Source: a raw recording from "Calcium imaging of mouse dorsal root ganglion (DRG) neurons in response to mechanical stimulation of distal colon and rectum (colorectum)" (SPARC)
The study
The authors record dorsal root ganglion (DRG) neurons in ganglia still connected to the colorectum ex vivo, to characterise how colorectal afferents respond to mechanical and chemical stimuli and in which ganglia they lie.

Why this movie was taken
It is one of many recordings, collected to map responsive neurons across ganglia, and was not chosen for what it shows. It films the L1 DRG of a male mouse (20.7 weeks, zymosan group). VGLUT2 sensory neurons express GCaMP6f (brighter when calcium rises); widefield. The stimulus, read from the file name, is fluid flow along the colorectal lining (mucosal shear); onset times are not recorded. Only a small share of the neurons serve the colon. Top: fluorescence as deposited, reduced in size. Bottom: same field, aligned, each spot's rise over its baseline relative to its surroundings (black none, white 4%), lightly smoothed; it hides field-wide changes, and movement, focus shifts or debris can light it up. Rings or crescents there during shifts are probably dust. 175 frames, about 0-35 s (timed from this mouse's other recordings); one frame in 12 kept, so brief events can be missed. Scale unknown.

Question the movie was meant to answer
Do any neurons in this ganglion change their calcium signal during mucosal shear, and if so, which and when?

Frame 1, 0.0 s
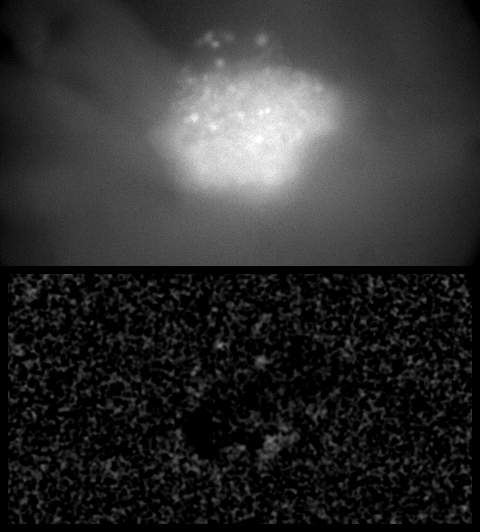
This is an L1 dorsal root ganglion, which houses the cell bodies of sensory neurons whose peripheral axons run to the body, a small share of them to the colorectum, and whose central axons enter the spinal cord. When flow shears the mucosa, mechanically sensitive endings should depolarise and fire. Spikes that reach the soma open voltage-gated calcium channels, and GCaMP6f in the VGLUT2 neurons reports that calcium entry. The recording asks which somata, if any, are driven by shear; zymosan, used elsewhere to sensitise colorectal afferents, might lower their threshold.

At the start, the ganglion appears mostly quiet. Packed neurons give it a diffuse glow, with a few distinct bright somata within it and a loose group just beyond its upper margin. That brightness alone could reflect high GCaMP expression, resting calcium or shallow depth rather than firing. Against baseline, only two small spots near the upper part of the ganglion are faintly raised, possibly somata with slightly higher calcium, but one frame cannot separate them from noise. The broader raised patch along the lower border lies across from a darkened area, which suggests tissue displacement or focus more than neuronal activity. Whether shear has begun is unknown.

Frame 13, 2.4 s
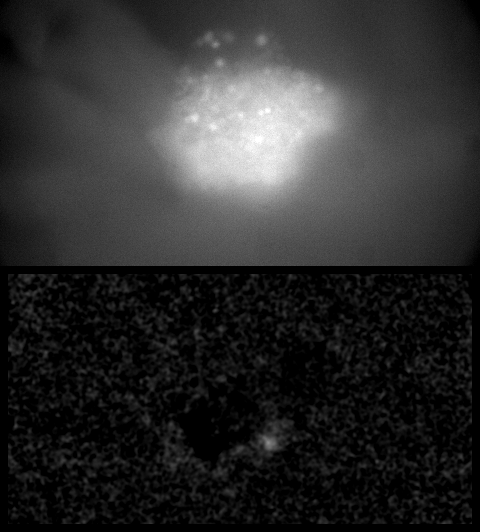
Two neurons in the upper ganglion probably carry brief calcium transients. The soma just above the bright pair, already raised at the start, strengthens to about 0.6 s, then fades and is close to background by about 1.8 s. The second, nearer the upper margin, is highest in the first frame, falls by more than half within 0.8 s and is nearly lost by about 1.4 s. Both stay compact and in place while they fade smoothly, which makes them more credible than the noise I could not exclude earlier. A short burst of spikes would fit each: calcium enters the soma, then is pumped out and buffered, and GCaMP6f dims within about a second. The upper-margin neuron must have begun before the recording, so only its decay is seen.

By 2.4 s a compact focus brightens inside the raised patch at the lower border. This could be a deeper, blurred neuron starting to respond, but the adjoining darkened area has also spread slightly, so tissue movement or a focus shift remains possible. With shear onset unknown, neither neuron's signal can be called shear-evoked rather than spontaneous.

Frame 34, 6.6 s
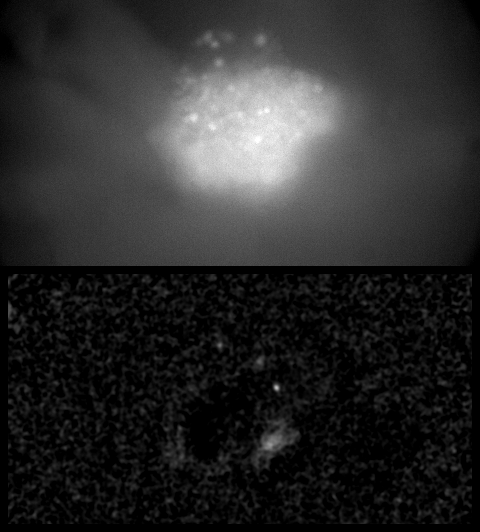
Three neurons probably fire in this interval, with staggered timing. The one just above the bright pair, active at the start, rises again from 2.6 s, peaks near 3.8 s at 4-5% above its surroundings, dips at 4.4 s, peaks again near 5.2 s and has fallen to about a third by 6.6 s. Two bursts of spikes would fit, the second adding calcium before the first load was cleared. A second, smaller soma deeper in the ganglion is faint at 4.4 s, bright at 5.2 and 6.0 s, and only slightly weaker at 6.6 s, suggesting slower clearance or continued firing. The upper-margin soma that was dimming at the start brightens again from about 5.0 s and is clear by 5.6 s. A fourth compact spot, toward the ganglion's opposite flank, peaks near 4.8 s and fades by about 6.4 s; it is weaker and remains provisional. Such different time courses argue against a shared focus shift.

The lower-border patch nearly vanishes at 3.8 s, then returns broader and comes and goes again, so movement now explains it better than the deep neuron I suggested. Clustered onsets could reflect shear, but spontaneous firing remains possible.

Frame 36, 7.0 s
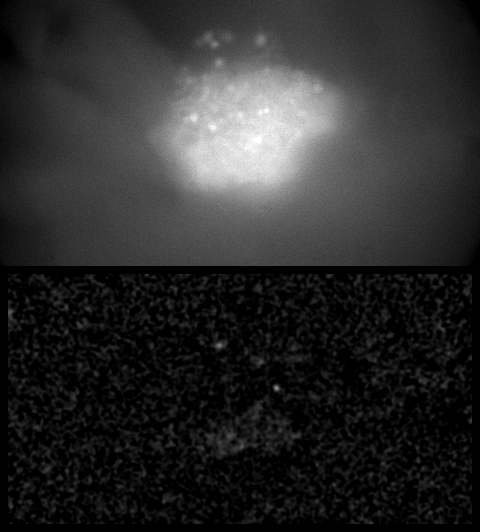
Three neurons active earlier carry on with separate calcium courses. The deeper neuron's compact spot stays in place and dims from 6.6 to 7.0 s by roughly a quarter. It has been raised since about 4.4 s, which fits continued low-rate firing or slow calcium clearance; these frames cannot separate the two. The upper-margin soma, already raised since about 5.2 s, holds and strengthens slightly to 7.0 s, so it is probably still firing. Between these two, the neuron just above the bright pair, which peaked at 3.8 and 5.2 s, finishes its decay, now weak but still in place.

Over the same 0.4 s, the lower-border patch disperses and spreads into the formerly darkened area beside it. That is too fast and too reciprocal for calcium spreading between neurons, so a tissue or focus shift is more likely. The bright central soma stays sharp through it, and the three compact spots each keep their own trend, so the shift does not account for them. None of these signals can yet be tied to shear.

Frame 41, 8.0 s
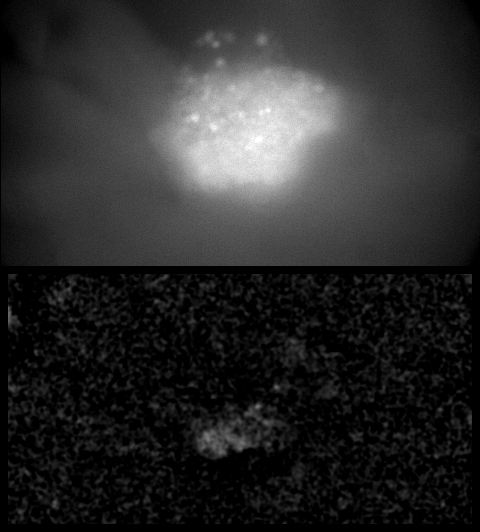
The upper-margin neuron now clears its calcium, probably as firing stops or slows and calcium is pumped out and buffered. Its spot stays raised to about 7.4 s, halves by 7.8 s and is nearly lost by 8.2 s. Having been up since about 5.2 s, it looks like some two seconds of repeated spiking rather than a single brief burst. The deeper neuron follows another course: it has lost about half its peak by 7.4 s, then holds that level to 8.0 s, which favours a little residual firing over simple clearance. The neuron just above the bright pair finishes its decay and is lost by 8.0 s.

Meanwhile the ganglion itself probably shifts or tilts. From 7.2 s the lower-border patch strengthens with a sharp dark edge beside it, a diffuse patch appears in the upper ganglion, and the bright somata move slightly together. Because this shift overlaps the fading, focus loss could contribute to the dimming. A small new spot on the bright central soma, at the patch's upper edge, is also suspect. No new neuron convincingly fires here.

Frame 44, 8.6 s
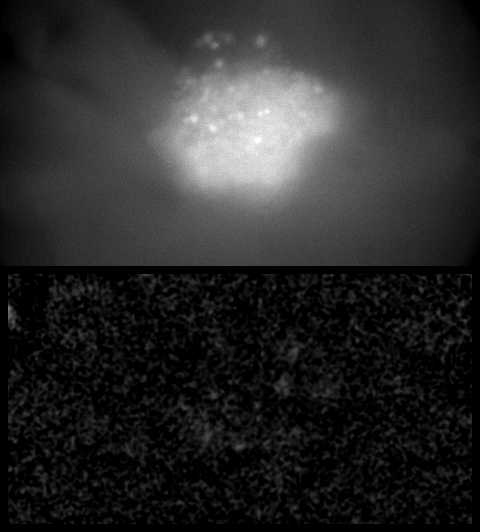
The ganglion is probably settling back towards its earlier position or focus. The broad lower-border patch is still strong at 8.2 s, halves by 8.4 s and is nearly gone at 8.6 s, and the dark edge beside it disappears too. Such a coordinated reversal points to tissue movement, not many neurons clearing calcium at once. The suspect spot on the bright central soma fades with the patch, so it was probably part of that shift.

One signal behaves differently. The deeper neuron slowly loses its remaining calcium, while a weak patch grows beside it from 8.2 s, centred about a soma-width away and somewhat broader than that cell. It is therefore not just the deeper neuron's residual calcium. A neighbouring, perhaps blurred neuron could be starting to fire, but refocusing next to bright cells could also produce it. The upper ganglion shows only a weak, diffuse rise. The neuron just above the bright pair does not return as the tissue does, which favours a real calcium decay over focus loss. No clear shear response emerges.

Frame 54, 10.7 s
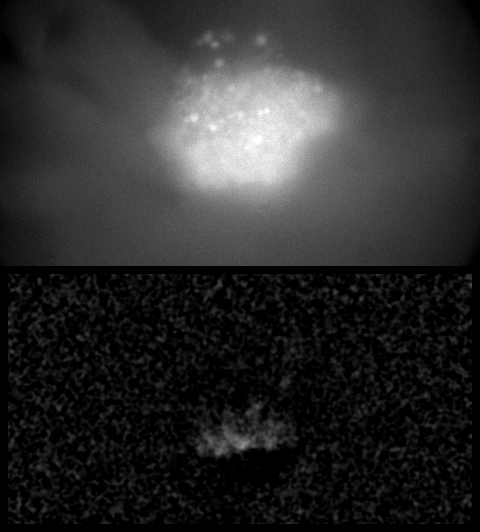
The upper-margin neuron probably fires again before the ganglion next moves. Its compact spot, faint at 8.6 s, is clear at 9.1 s, peaks at 9.3 s, halves by 9.7 s and is lost by about 10.5 s. It lies at the same place and has the same size as the soma that was dimming at the start and active from about 5 to 8 s, so one neuron is bursting repeatedly. Each brief course fits a short run of spikes followed by calcium clearance. Beside the deeper neuron's site, the weak neighbouring patch tightens by 9.1 s and stays in place to 10.3 s, while the diffuse patches around it come and go. This mildly supports a second, adjacent neuron with sustained calcium, but it rises only about 2% over its surroundings, so it stays provisional.

By 10.7 s the lower-border band returns with its sharp dark edge, and the bright central soma blurs. Many neurons firing together is therefore unlikely. The neighbouring patch weakens in the same step, so focus loss may contribute. Neither signal can be tied to shear.

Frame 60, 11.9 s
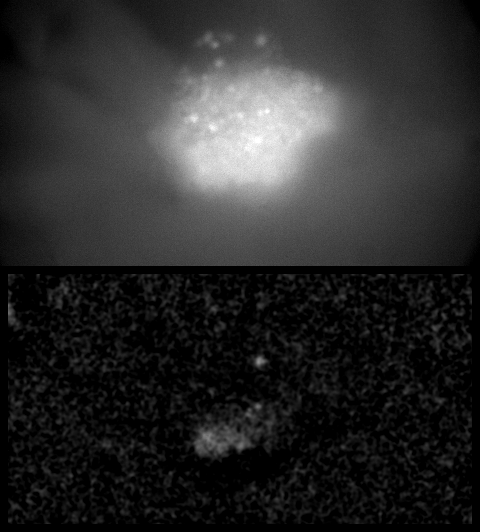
The neuron just above the bright pair of somata is probably firing again. Its compact, soma-sized spot is barely above background at 10.9-11.1 s, climbs from 11.3 s and is bright at 11.7 and 11.9 s. A stepwise climb over most of a second fits repeated spikes, each adding calcium before the last load is cleared, more than a single spike. It has the same position and size as the cell that was active in the first second and again from 2.6 to about 7 s, so this is a recurrently bursting neuron, now with a smaller peak.

The spot rises while the lower-border band barely changes, and holds when that band loses one side at 11.9 s, so tissue movement is an unlikely cause. The small spot over the bright central soma remains suspect because it sits on the band's edge. The weak patch beside the deeper neuron's site fades into background by about 11.5 s, consistent with calcium clearance, though focus could contribute. With shear onset unknown, the new rise could be evoked or spontaneous.

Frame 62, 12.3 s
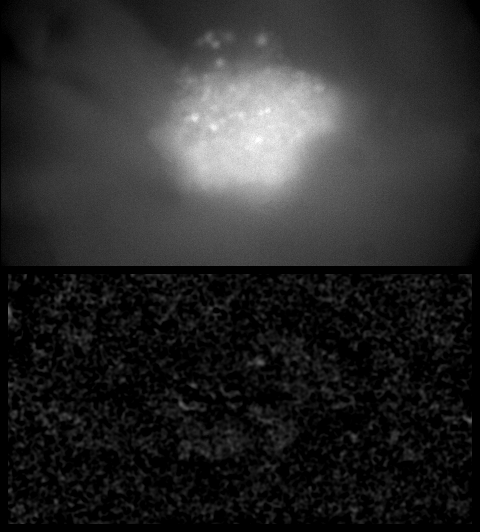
The neuron just above the bright pair of somata has probably stopped or slowed its firing, and its calcium is being cleared. Its spot dims slightly by 12.1 s, still compact and in place, then is faint and smeared at 12.3 s. Coming after the stepwise climb, this gives a transient of about a second, as expected if a short spike train ends and calcium is pumped out and buffered. Only the early dimming is fairly clean, because the ganglion itself moves in the later step and blur probably speeds the apparent fall.

The lower-border band weakens and then disperses, its dark edge fades, and thin crescents appear near the bright left somata, all signs of displacement, with dust probably making the crescents. The suspect spot over the bright central soma spreads out and is lost along with the band, strengthening the movement explanation. No new neuron convincingly fires, and a link to shear remains untestable.

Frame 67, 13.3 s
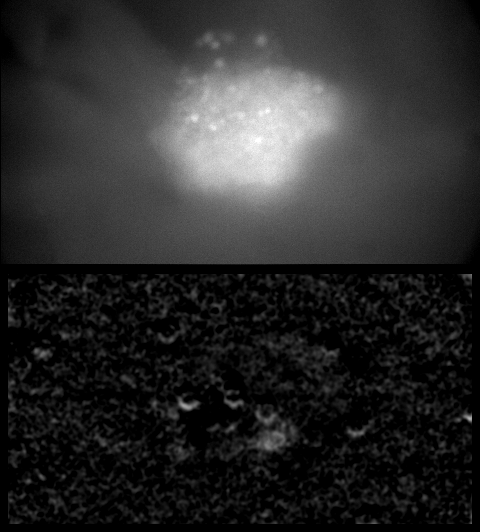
The upper neuron above the bright pair of somata finishes clearing its calcium. Its spot is still visible in place at 12.3 s, fainter at 12.5 s, barely there at 12.7 s and lost by 12.9 s. This gradual fall, about a second after the peak, fits calcium being pumped out and buffered once firing stops or slows, although the continuing movement could still exaggerate it.

The ganglion itself probably slides away until about 13 s and is then held in its shifted position. Similarly shaped crescents sharpen together to about 13.0 s and then stop growing. Some lie outside the ganglion where there are no obvious neurons, so dust left behind by the shifting tissue explains them better than calcium does.

A patch near the lower edge, beyond the bright central soma, builds from 12.5 s and is strongest at 13.3 s. A deep, blurred neuron or several neurons firing could do this, but the patch is broad, lies where earlier movement signals arose and grows along with the crescents, so movement is likelier. No new neuron convincingly responds, and nothing here can be tied to shear.

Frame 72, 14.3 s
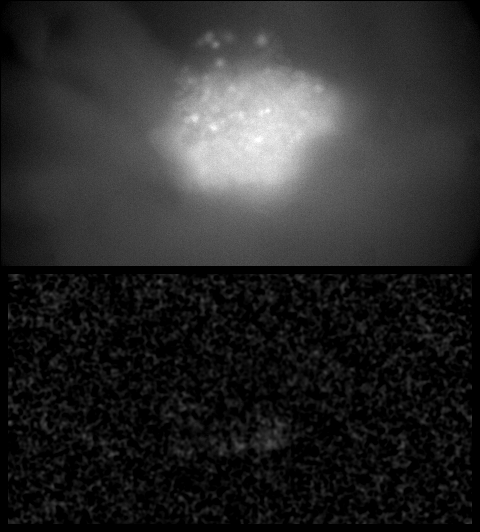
The ganglion probably stays displaced until about 14.1 s, then returns close to its earlier position or focus by 14.3 s. The crescents keep their shape and place through 13.9 s, weaken slightly at 14.1 s and then vanish together, including those outside the ganglion.

The patch beyond the bright central soma is strongest around 13.5 s, eases by 14.1 s and mostly collapses in that same final step, as does the weak haze in the upper ganglion. Neurons clearing calcium would not be expected to fade in step with dust outside the tissue, so movement accounts for most of the patch. A faint, broad band remains near the lower edge; residual displacement is likelier, though a weak, blurred signal from deep neurons cannot be excluded.

No compact, soma-sized transient appears, so these frames give no evidence of a shear response.

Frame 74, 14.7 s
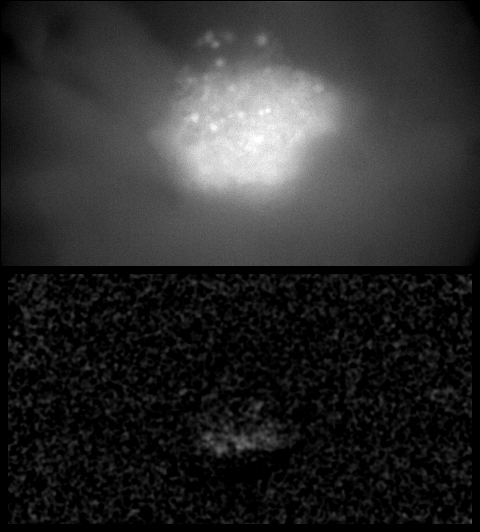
The ganglion probably shifts or tilts again, with no neuron clearly starting to fire. The lower-border band brightens in one step by 14.5 s with a sharp dark edge beside it, then barely changes to 14.7 s. The bright central soma blurs in the same step while the texture of the surrounding lower ganglion becomes crisper, and the bright pair and left somata stay distinct. The lower ganglion is therefore probably tilting or sliding so that cells at another depth come into focus, rather than the whole tissue moving evenly. Many deep neurons firing at once could raise a broad band, but would not by itself blur one soma or darken the tissue margin.

The small spot over the central soma returns with the band, as it did in earlier shifts, so it is probably blur rather than calcium entry. The band also strengthened near 7.4 and 10.7 s, so pump pulsation, or pulling through the attached tissue, might be moving the ganglion repeatedly. No shear response is evident.

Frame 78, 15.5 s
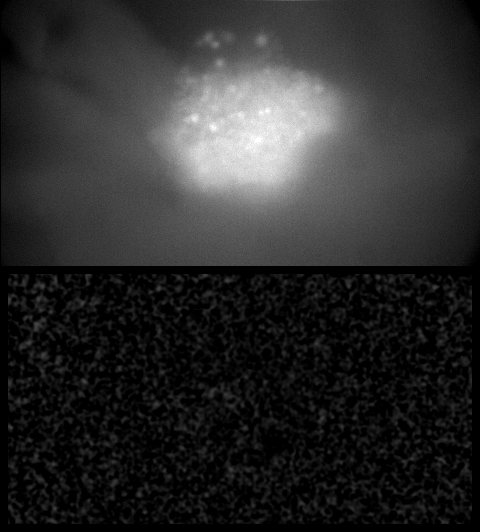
The ganglion probably relaxes back towards its resting position or focus, this time gradually. The lower-border band weakens at 14.9 and 15.1 s, leaves only a trace at 15.3 s and is lost in background by 15.5 s. A fall over about 0.8 s could by itself pass for neurons clearing calcium, but the darkened margin beside the band recovers over the same period. Paired gain and loss across the tissue edge is better explained by slow mechanical recoil than by calcium pumps in many cells. The small spot over the bright central soma fades with the band, again fitting blur rather than firing.

With the movement signal gone, the upper neurons and the one beside the bright pair show no clear calcium rise, so none appears to be firing strongly at this moment. A weak patch near the left somata at 15.5 s barely exceeds noise. No shear response is evident, though flow timing remains unknown.

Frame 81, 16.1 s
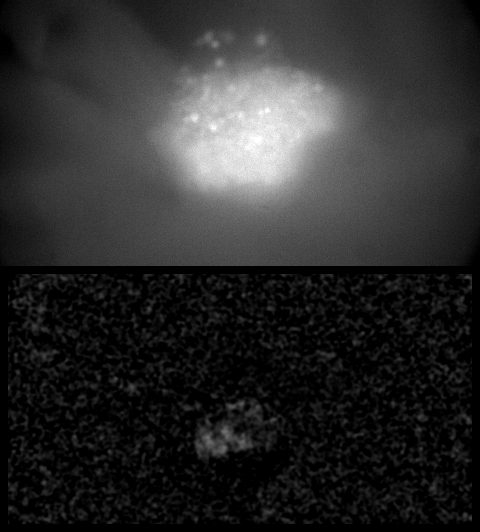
The ganglion probably shifts or tilts again, within about a second of settling, and no neuron clearly starts to fire. The lower-border band is faint at 15.7 s, strong by 15.9 s and nearly unchanged at 16.1 s, while the adjacent margin darkens. Synchronous spikes in many deep neurons could raise calcium this fast, but the paired darkening and the familiar site favour displacement or tilt.

Two small spots near the bright central soma appear at 15.7 s and could have been individual neurons. They merge into a broader, arched patch as the band grows, so shifting bright tissue explains them better than separate calcium transients. The upper neurons and the one beside the bright pair show no clear rise.

The return comes only about 1.2 s after the 14.5 s shift, against more than 3 s between the earlier ones I listed. That weakens my idea of regular pump pulsation at that longer spacing, though irregular pulling through attached tissue remains possible. No shear response is evident.

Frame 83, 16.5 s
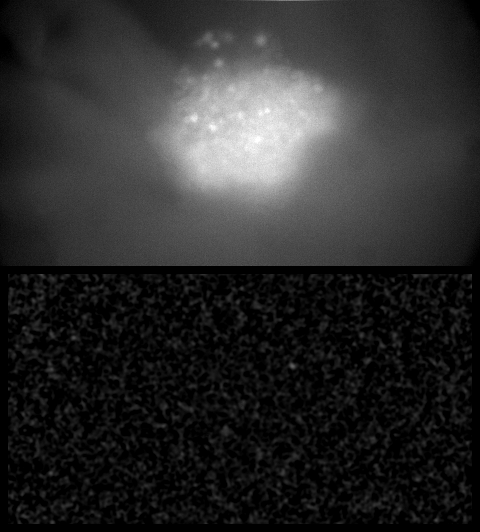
One neuron in the upper ganglion, beyond the bright pair toward the flank opposite the left somata, may be starting to fire. Its small, compact spot is hardly visible at 16.1 s, faint at 16.3 s and clearer in the same place at 16.5 s, where the raw image also hints at a small soma. Calcium entering during a few spikes could produce this rise. It strengthens as the movement signal disappears, unlike the suspect spots that grew and faded with the band. However, refocusing could also sharpen a soma here, so the rise stays provisional. It is not the upper neuron active around 11.9 s: it lies several soma-widths away and is smaller, and that cell is silent now.

The ganglion itself probably returns to its resting position or focus: the lower-border band weakens by 16.3 s and is lost by 16.5 s as the darkened margin recovers. A faint speck remaining inside its former area was part of the band, so it is probably residue. A link to shear remains untestable.

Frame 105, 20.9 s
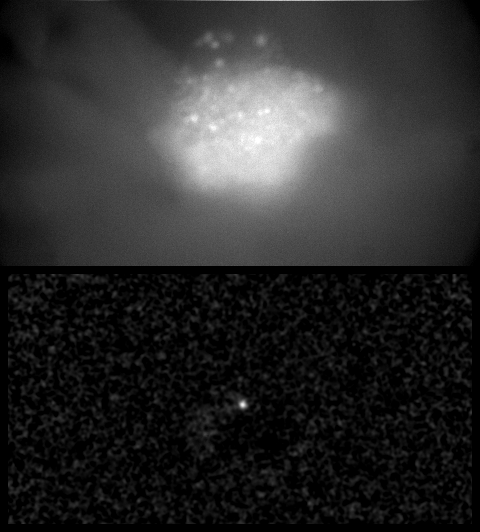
Two neurons probably fire in turn. The upper neuron that began to brighten at 16.5 s has a real calcium transient: its spot is strong and fixed in place at 17.3 and 17.9 s, weaker at 18.7 s, faint at 19.5 s and gone by about 20 s. Crescents and lower-ganglion patches change around it meanwhile, so the refocusing I considered earlier is now an unlikely explanation. A signal above half its peak for roughly 2.5 s fits a spike train followed by calcium buffering and extrusion.

A second neuron, deeper in the ganglion between the bright central soma and the left somata, then responds. Its site is faint within a diffuse movement patch at 20.1 s, is already compact and bright by 20.5 s and keeps climbing to 20.9 s, among the strongest signals so far, while that patch weakens. Calcium entering faster than it is cleared during sustained spiking explains this opposite behaviour better than displacement. Sequential firing could reflect different shear thresholds, but spontaneous activity fits equally well.

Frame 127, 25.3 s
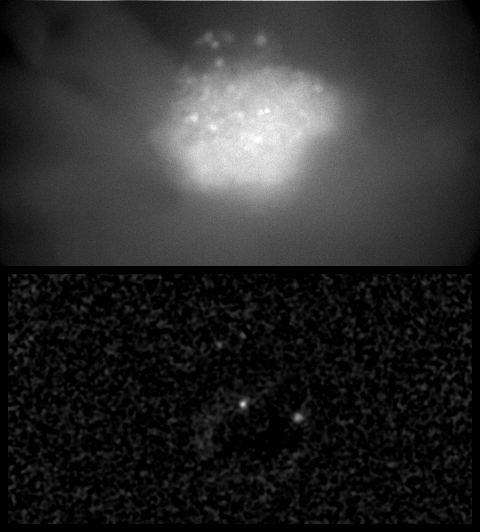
Two neurons now hold raised calcium at the same time, among the most convincing activity so far. The one between the bright central soma and the left somata peaks near 21.5 s, dims until about 24.5 s and partly recovers by 25.3 s. The second lies across the bright central soma, toward the ganglion's opposite flank. It is faint from about 21.3 s, climbs to a maximum around 23.1-23.9 s, then eases slightly.

Both spots stay compact and fixed for seconds while the diffuse patch and darkened area change little, so displacement is an unlikely cause. The second cell's gradual climb fits repeated spikes adding calcium faster than it is cleared; the first cell's late recovery may be renewed firing.

Overlapping, staggered activation could reflect shear reaching endings with different positions or thresholds, but without flow timing spontaneous firing remains possible. Two weak spots appear near the upper margin by 25.3 s. One, rising from about 24.9 s, is at the site of the upper-margin soma that burst around 5-8 and 9.3 s, so that neuron is probably firing again. The other, beside it, is provisional.

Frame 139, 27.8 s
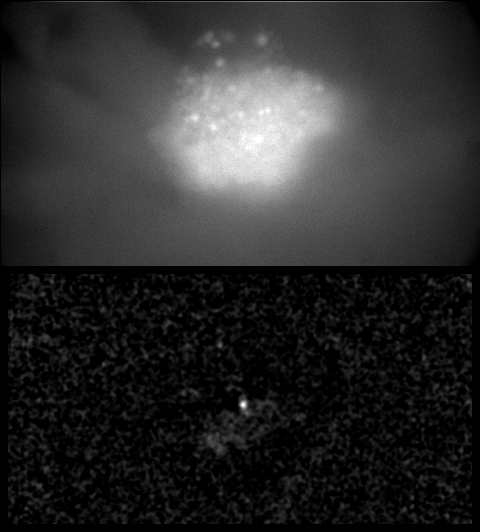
Four neurons now follow separate calcium courses. The one on the ganglion's opposite flank probably slows or stops firing: its spot holds until about 26.1 s, is halved by 27.0 s and is weak by 27.8 s. Most of this fall precedes the new tissue shift, so calcium extrusion and buffering explain it better than focus loss. The neuron between the bright central soma and the left somata instead climbs from about 26.6 s to a peak near 27.4 s, supporting the renewed firing I suggested earlier.

The recurrent upper-margin neuron strengthens to 26.1 s, dips slightly near 26.6 s, recovers at 27.2-27.4 s and fades by 27.8 s, as expected from two spike bursts. Its companion is also credible: it peaks, compact and in place, at 25.9-26.1 s and is gone by about 27.0 s, before the tissue moves, so it probably fired one short burst.

From 27.4 s a diffuse patch brightens, then spreads into the darkened area, so the ganglion is probably moving again; this may distort the brightest spot. Such independent timing suits separate afferents, shear-driven or spontaneous.

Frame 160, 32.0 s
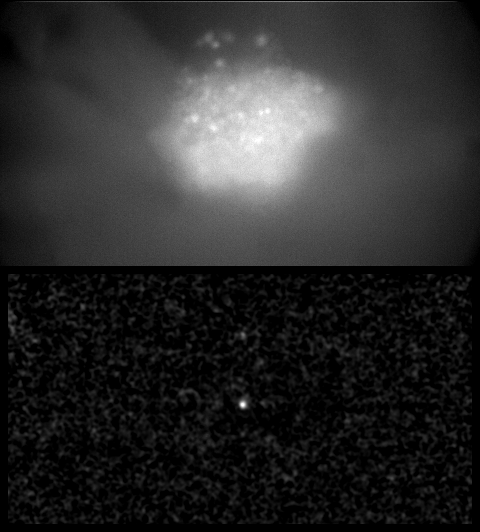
Three neurons probably fire in this interval, with different timing. The one between the bright central soma and the left somata has held raised calcium since about 20.5 s. Its compact spot dims by 29.0 s to roughly two-thirds of its 27.4 s level, recovers, and is strong again at 31.4-32.0 s. Repeated spiking fits this better than one slow clearance, and the spot stays bright as the lower patch vanishes, so movement is not its cause.

The recurrent upper-margin neuron has weakened by 28.2-28.6 s, brightens again to 29.8 s and fades by 31.4 s, suggesting another burst. Its companion is weak at 29.8 s, jumps to its brightest at 30.4-30.6 s and falls to about a third by 32.0 s. This rapid rise and slower decay fits a burst, its second and much the stronger, followed by calcium extrusion and buffering.

From 31.8 s the neuron just above the bright pair begins to brighten. A smaller spot at the patch's far end disappears with it, so that one is probably displacement. The staggered activity could include shear-driven afferents, but spontaneous firing remains possible.

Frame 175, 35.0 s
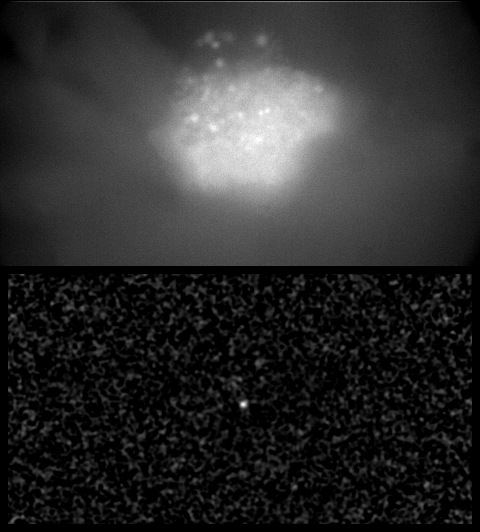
One neuron, between the bright central soma and the left somata, keeps its calcium high to the end of the recording. Its spot dips modestly around 33.2-33.4 and 34.4-34.6 s and recovers each time, so repeated spiking still fits. Being raised for about 14 s with partial dips would suit a slowly adapting afferent or ongoing spontaneous discharge.

The neuron just above the bright pair probably fires two short bursts. Its spot is brightest at 32.6 s, falls to about a third by 33.4 s, peaks again at 34.6-34.8 s and is weaker at 35.0 s. The bright somata stay sharp through both, favouring calcium entry and clearance over focus change. It has the position and size of the cell active in the first 7 s and near 11.9 s, so one neuron bursts at both ends of the recording. The companion at the upper margin finishes its decay by about 33.8 s.

Several neurons therefore changed calcium during this recording, as convincingly in the first 7 s as after 20 s, but without flow timing none can be called shear-responsive.

